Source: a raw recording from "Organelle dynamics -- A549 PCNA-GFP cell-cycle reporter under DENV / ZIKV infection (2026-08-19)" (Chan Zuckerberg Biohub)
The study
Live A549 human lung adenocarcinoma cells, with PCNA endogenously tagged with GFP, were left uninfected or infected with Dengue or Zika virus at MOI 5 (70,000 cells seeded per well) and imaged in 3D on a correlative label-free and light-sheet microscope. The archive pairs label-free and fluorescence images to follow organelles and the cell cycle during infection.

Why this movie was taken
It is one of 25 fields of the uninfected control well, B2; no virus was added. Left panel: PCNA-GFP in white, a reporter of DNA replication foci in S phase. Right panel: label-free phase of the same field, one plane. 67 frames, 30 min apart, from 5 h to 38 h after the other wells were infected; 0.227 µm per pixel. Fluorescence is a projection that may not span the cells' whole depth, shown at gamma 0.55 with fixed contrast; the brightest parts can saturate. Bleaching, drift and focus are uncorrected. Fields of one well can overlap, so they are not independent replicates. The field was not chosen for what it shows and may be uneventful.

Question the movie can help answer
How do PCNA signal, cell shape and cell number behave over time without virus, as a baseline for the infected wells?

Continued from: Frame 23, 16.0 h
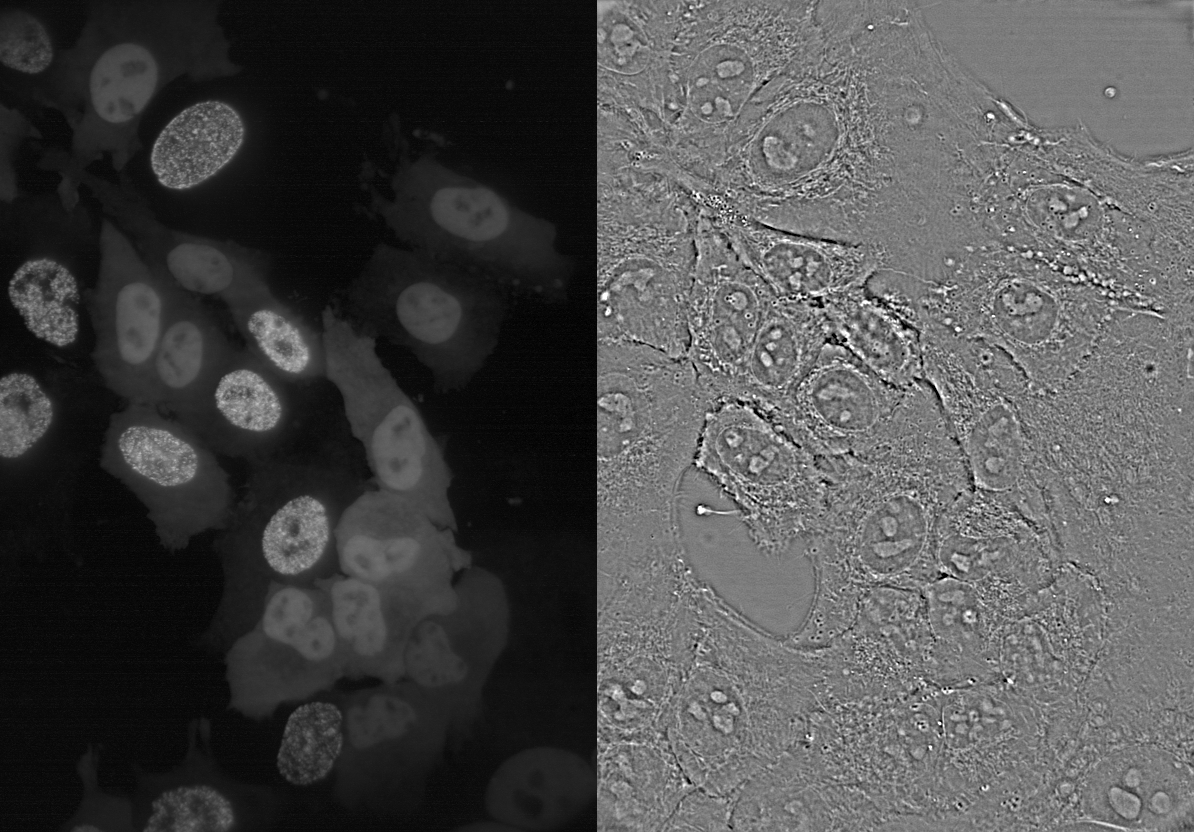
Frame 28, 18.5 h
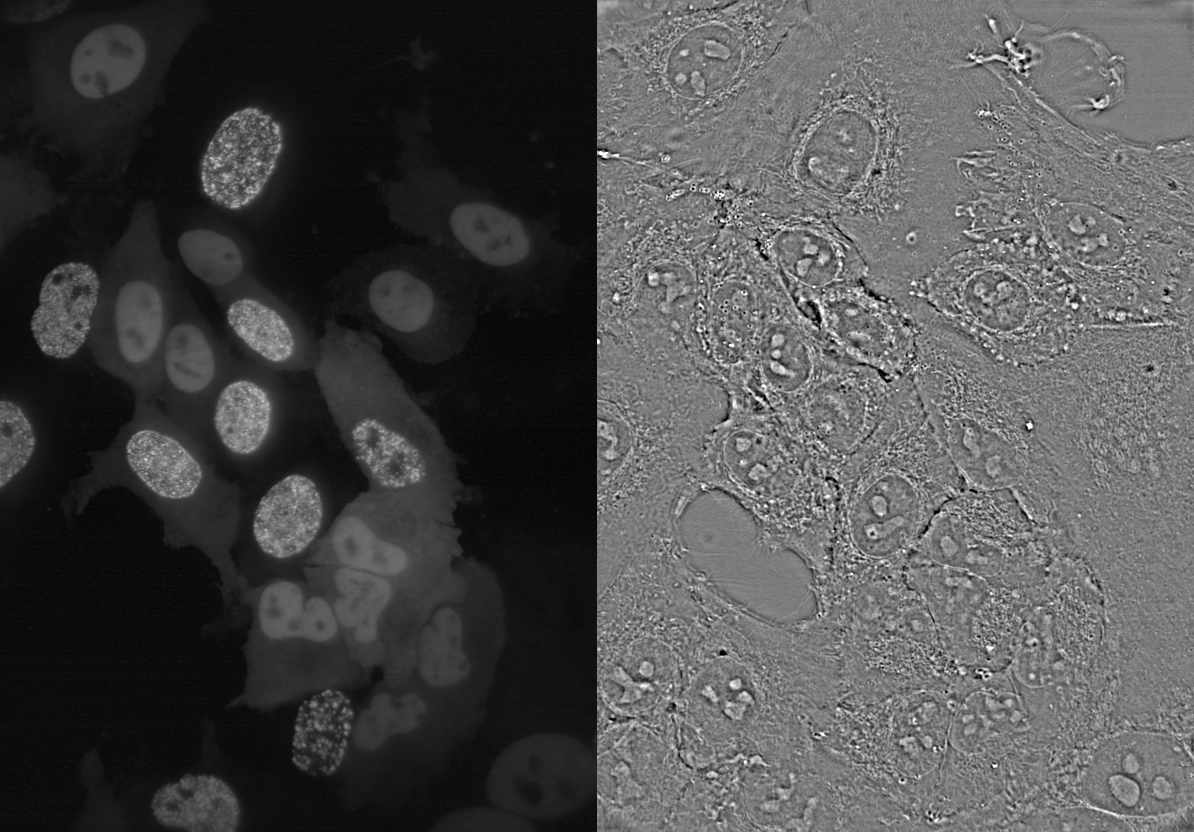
One more cell has started S phase: the elongated cell with abundant cytoplasmic PCNA had a diffuse nucleus at 17.5 h, then bright, clumped foci by 18.0 h, so it had been in G1. Its cytoplasmic PCNA remains after S entry. Followed from its birth, it is a daughter of the upper central pair that divided at 7.0–7.5 h, so its G1 lasted about 10–11 h. Its sister and both daughters of the lower pair are still diffuse.

Other cells are advancing through S. The large nucleus above the central group changed gradually from fine foci to fewer, brighter ones, many along its rim, on a darkening nucleoplasm, consistent with replication moving toward later, peripheral chromatin. The long-replicating lower nucleus now has distinct, coarse foci after at least 13.5 h in S, while the three central nuclei keep dense, fine foci.

The daughters born by 14.5 h now show nuclear PCNA above cytoplasm, so their recovery took roughly 4 h. No cell entered mitosis.

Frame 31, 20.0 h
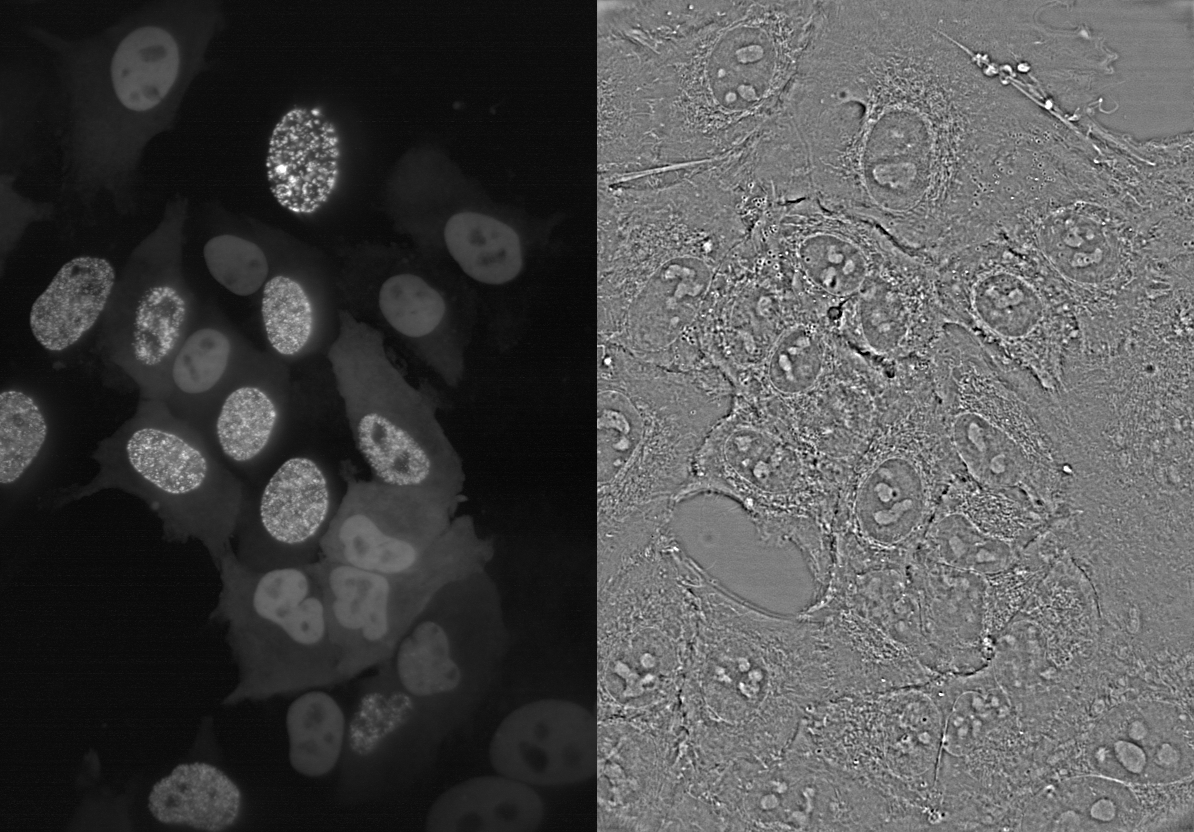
The long-replicating nucleus of the lower pair has finished S phase. Its coarse foci had thinned by 19.0 h and were replaced by diffuse PCNA by 19.5 h, so the last clamps came off within about 30 min. It had been replicating since at least 5.0 h, or 14 h or more, and is now presumably in G2.

Two other cells started S phase. A central nucleus went from diffuse at 19.0 h to faint foci at 19.5 h and bright clumps by 20.0 h, so it had been in G1. The irregular nucleus beside the finishing cell followed a similar course. From its position it is probably a daughter born by 14.5 h; if so, its G1 lasted only about 5 h, while its presumed sister remains diffuse.

The large upper nucleus gained larger, brighter foci on a darker nucleoplasm, probably clustered late-replicating heterochromatin. The elongated cell's clumps became finer, repeating the early-S pattern. No cell entered mitosis.

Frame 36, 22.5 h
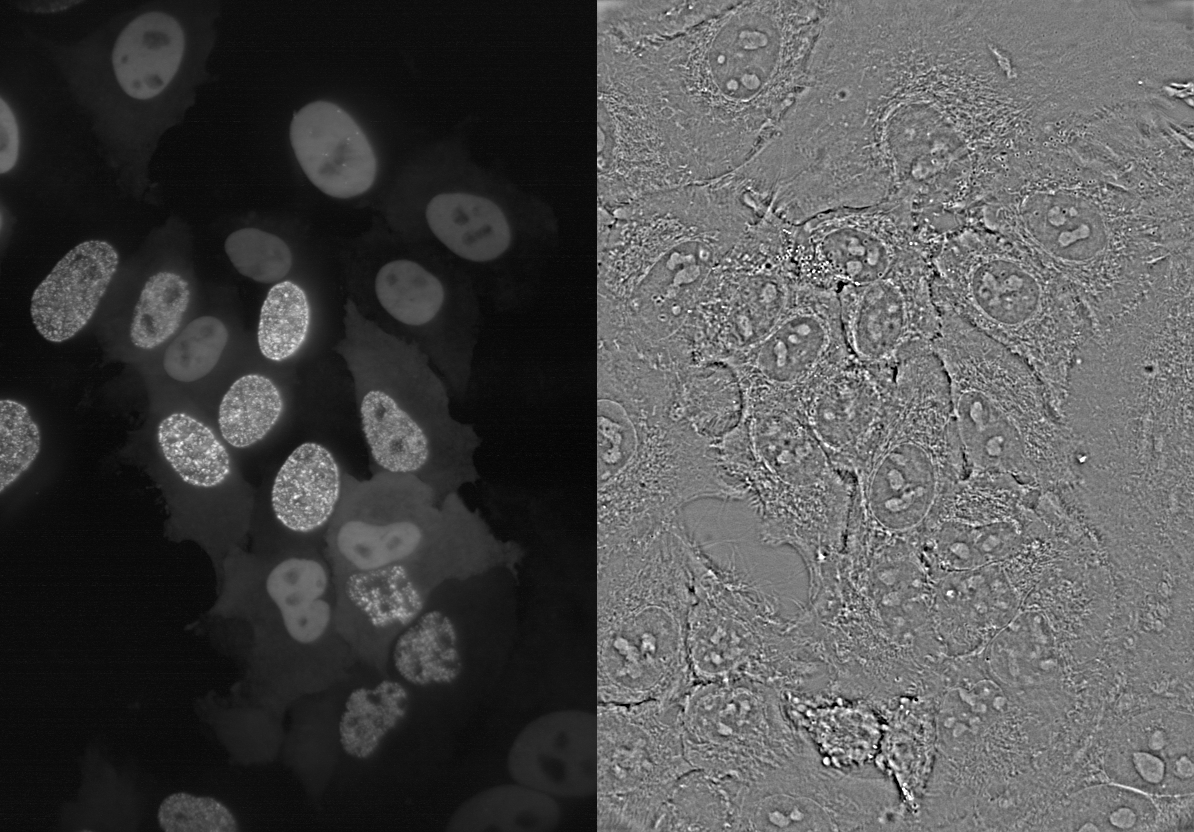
Two cells divided while replication turned over in their neighbours. The lower-pair cell that left S phase by 19.5 h was still flat at 21.0 h, rounded with its PCNA diluted through the cell at 21.5 h, and became two blebbing daughters by 22.5 h. Its G2 thus lasted about 1.5–2.5 h, even after an S phase of at least 14 h. The other cell, beside the gap, showed an aligned chromosome plate at 21.0–21.5 h and respreading daughters by 22.0 h, but no detectable PCNA-GFP, so counting fluorescent nuclei alone undercounts cells and divisions.

The large upper nucleus finished S: its big foci thinned by 21.0 h, leaving a few rim puncta at 21.5 h in otherwise diffuse PCNA as unloaded clamps refilled the nucleoplasm. Its S phase lasted about 15.5 h.

The presumed sister of the early-starting irregular nucleus began S near 20.5 h, about an hour later, supporting shared ancestry and a G1 near 5–6 h. Among the four central daughters of 7.0–7.5 h, a second one went from diffuse to clumped foci between 22.0 and 22.5 h, after a G1 of about 15 h. Its own sister and the elongated cell's sister remain diffuse, so G1 length differs even between sisters.

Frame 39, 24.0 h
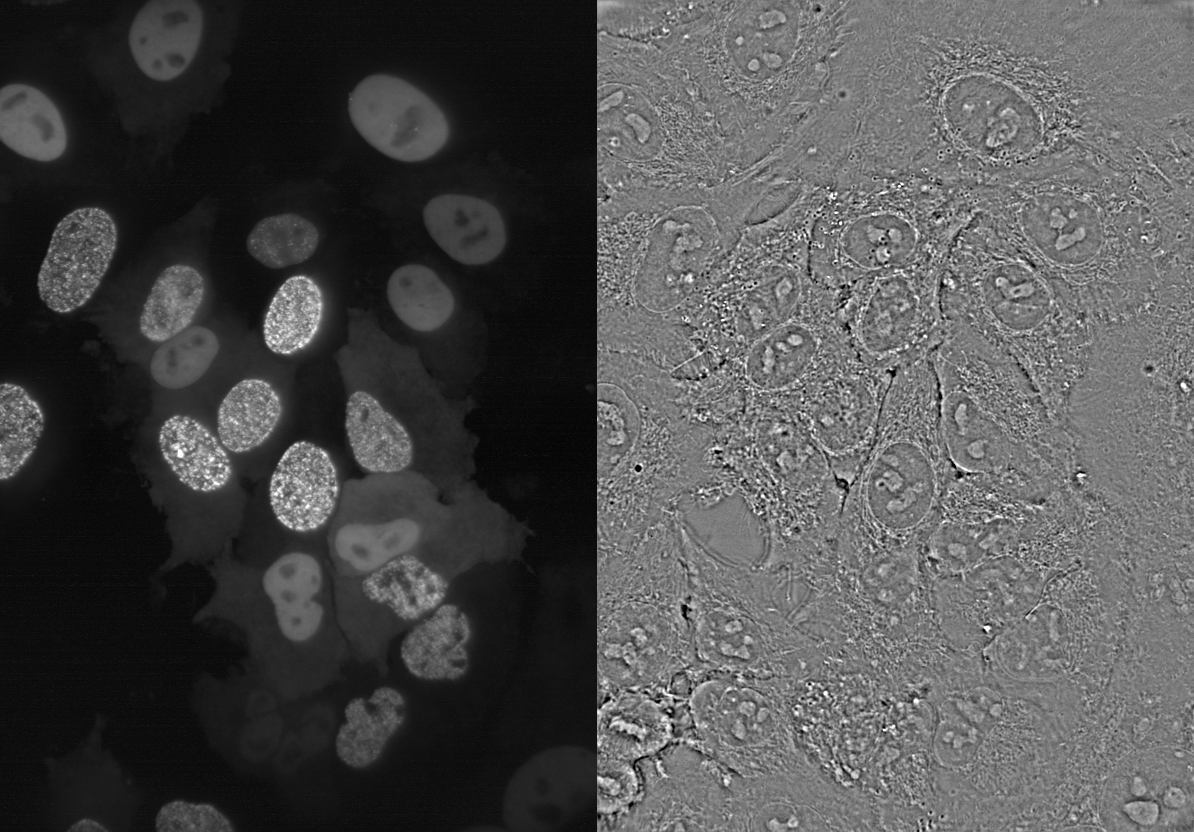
A small nucleus at the upper edge of the central group started S phase: its PCNA was diffuse at 23.5 h, then formed discrete foci on a darker nucleoplasm by 24.0 h. Soluble clamps were probably drawn onto newly fired origins. It is the inner daughter of the free-edge cell that divided by 11.0 h, so its G1 lasted about 13 h; its sister still holds diffuse PCNA.

Older S-phase nuclei are moving toward later replication. Two central ones have brighter, coarser foci, while the large upper-side nucleus shows more distinct foci on darker nucleoplasm. The recently started clumped nucleus is spreading its foci, and its two close neighbours remain diffuse.

The daughters seen at 22.5 h flattened by 23.5 h, but their nuclei show only faint outlines in PCNA, consistent with slow nuclear recovery. A second cell without detectable PCNA-GFP apparently divided at the lower side border: it was retracting at 23.5 h and two compact, blebbing cells lie there at 24.0 h.

The large upper nucleus keeps a few tiny puncta and has not entered mitosis, so a little replication or clamp retention may persist.

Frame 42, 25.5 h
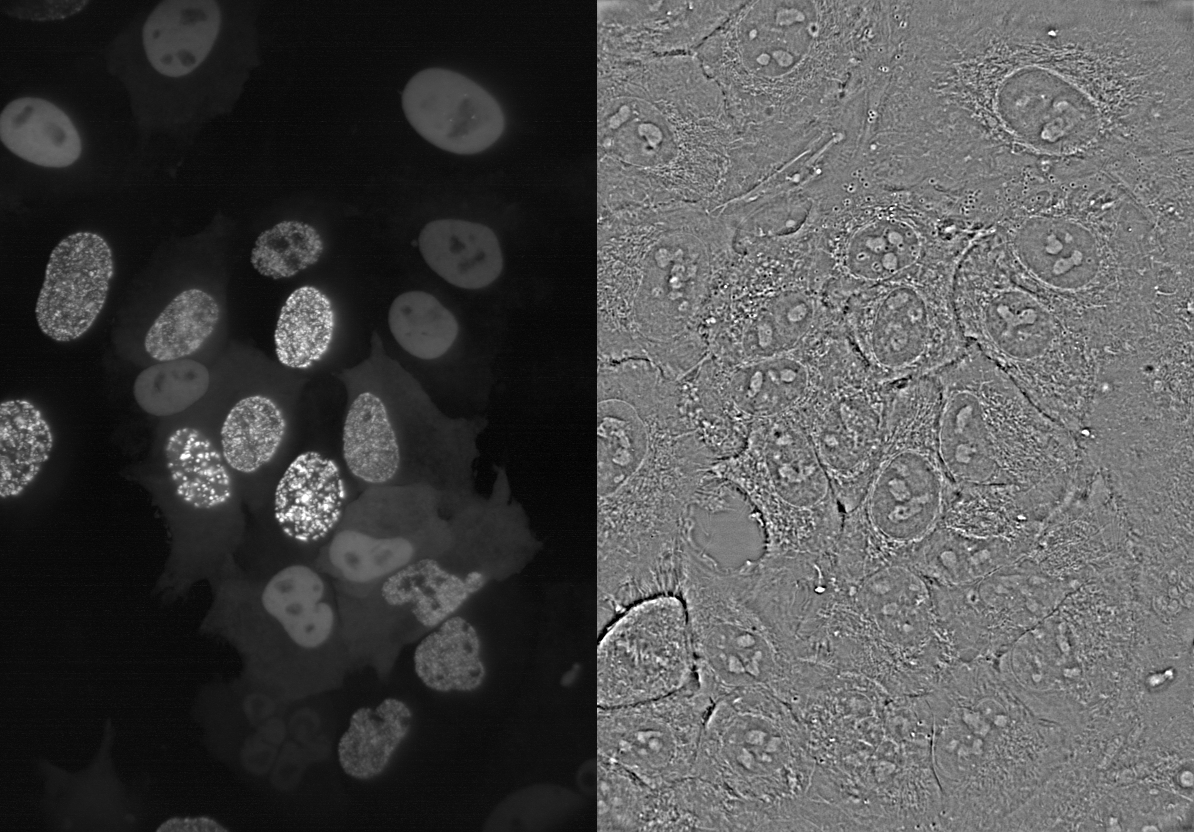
Several cells moved deeper into S phase while another prepared to divide. The two lowest nuclei of the central group now hold fewer, larger, brighter foci on a dark nucleoplasm, so both are probably copying clustered late-replicating chromatin. They reached this point from different starts: the one nearest the gap is the small nucleus that began S at 6.5–7.0 h, about 19 h ago, while the other began at 13.5 h, only 12 h ago. Neighbours that also began near 13.5–14 h keep denser, finer foci, so adjacent cells replicate at different rates. The small upper nucleus completed its switch: sparse foci on diffuse PCNA became dense foci by 24.5 h as the soluble pool fell, then spread more evenly by 25.5 h.

At the lower side border, a cell without detectable PCNA-GFP was flat at 24.5 h and contracting by 25.0 h. At 25.5 h it is a smooth-edged dome on retraction fibres, with a band of short bars across its middle that is probably the aligned chromosome plate. The compact pair below it has respread, supporting the division inferred earlier.

The large upper nucleus remains largely diffuse and undivided about 4 h after its main foci dispersed, longer than the earlier G2 phases.

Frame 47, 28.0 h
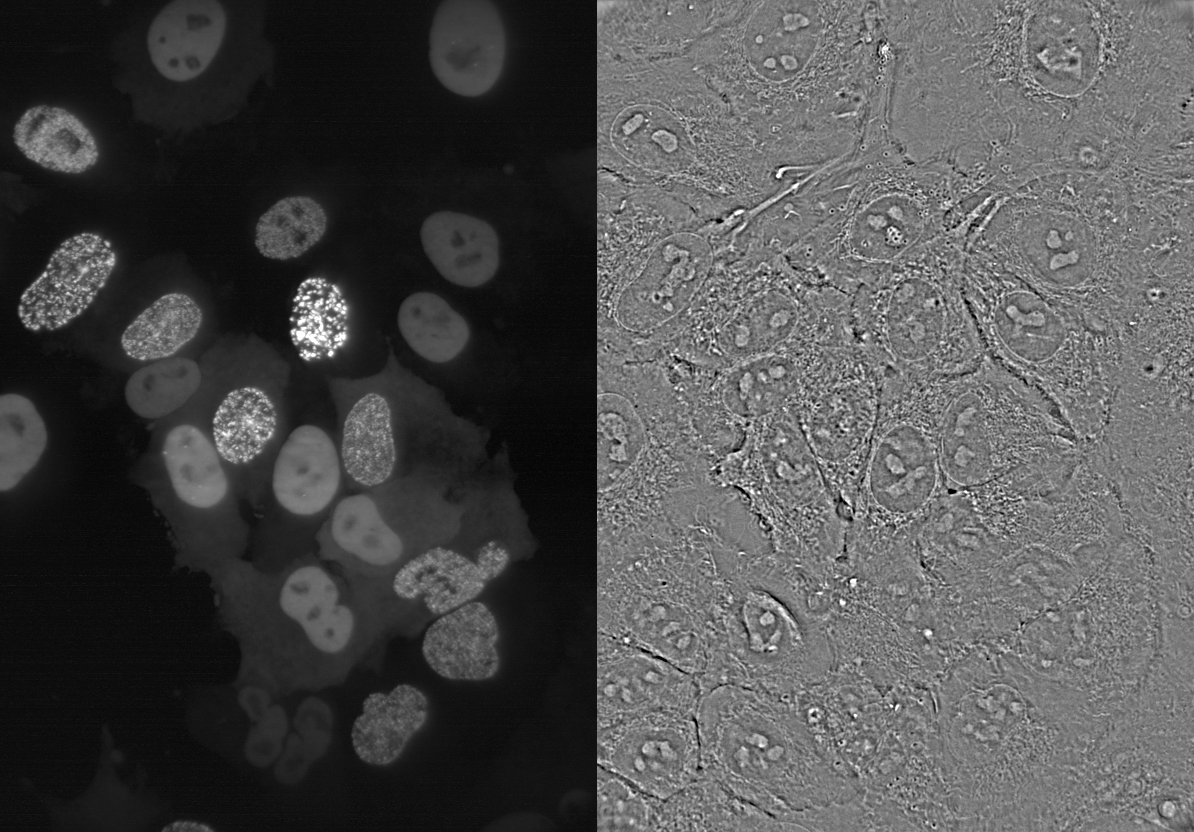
Three cells finished S phase within about 1.5 h. The late central nucleus nearest the gap had only a few puncta left on diffuse PCNA at 26.0 h and almost none by 26.5 h. The other late central nucleus and the side-border nucleus kept big foci until 26.5 h, showed scattered large spots at 27.0 h and were diffuse by 27.5 h. The nucleoplasm brightened as the foci vanished, so unloaded clamps rejoined the soluble pool. S lasted about 19.5 h in the first, which began at 6.5–7.0 h, about 14 h in the second and about 15 h in the third. All are presumably now in G2.

The upper side-border nucleus did the opposite: diffuse at 26.0 h, it held foci at 26.5 h and bright clumps by 27.0 h, placing it in G1 beforehand. The upper central nucleus now concentrates PCNA in large clumps, as in late S.

The rounded cell without detectable PCNA-GFP divided: at 26.0 h a dark seam crossed the flattening cell, and by 26.5 h a new boundary separated two nuclei with nucleoli where there had been one. The large upper cell remains undivided about 6.5 h after S, suggesting prolonged G2.

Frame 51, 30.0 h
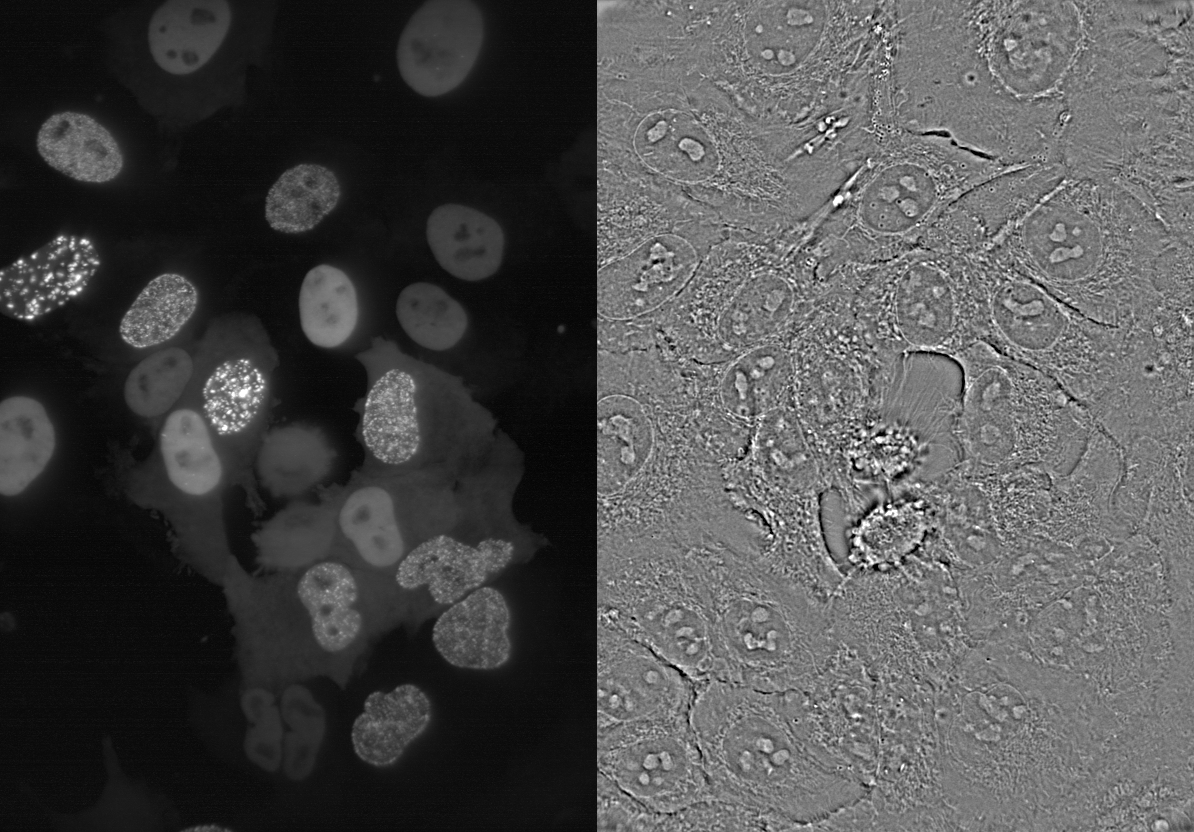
The late central cell that left S phase by 27.5 h has now divided, adding a cell. It was flat with nuclear PCNA at 29.0 h, contracting among retraction fibres with PCNA diluted throughout at 29.5 h, and two heavily blebbing daughters by 30.0 h. Envelope breakdown probably released the nuclear pool. Its G2 lasted roughly 1.5–2.5 h. The gap-side cell, which left S first, by 26.5 h, is still flat after at least 3.5 h, with a few tiny rim puncta, so mitotic order did not follow the order of S-phase exit.

The upper central nucleus finished S within an hour: packed large foci at 28.5 h became scattered bright spots on refilled nucleoplasm at 29.0 h, then diffuse PCNA by 29.5 h. Its last clustered heterochromatin was probably copied and its clamps unloaded, after about 15.5 h of S.

A third of the four central daughters switched from diffuse at 29.5 h to clumped foci at 30.0 h, ending a G1 of about 22.5 h, some 7.5 h after its sister. The upper side-border nucleus's early clumps became finer, while the large nucleus below it now has sparse, bright late-S foci. The large upper cell remains undivided about 8.5 h after its main foci dispersed, so its G2 is prolonged or arrested.

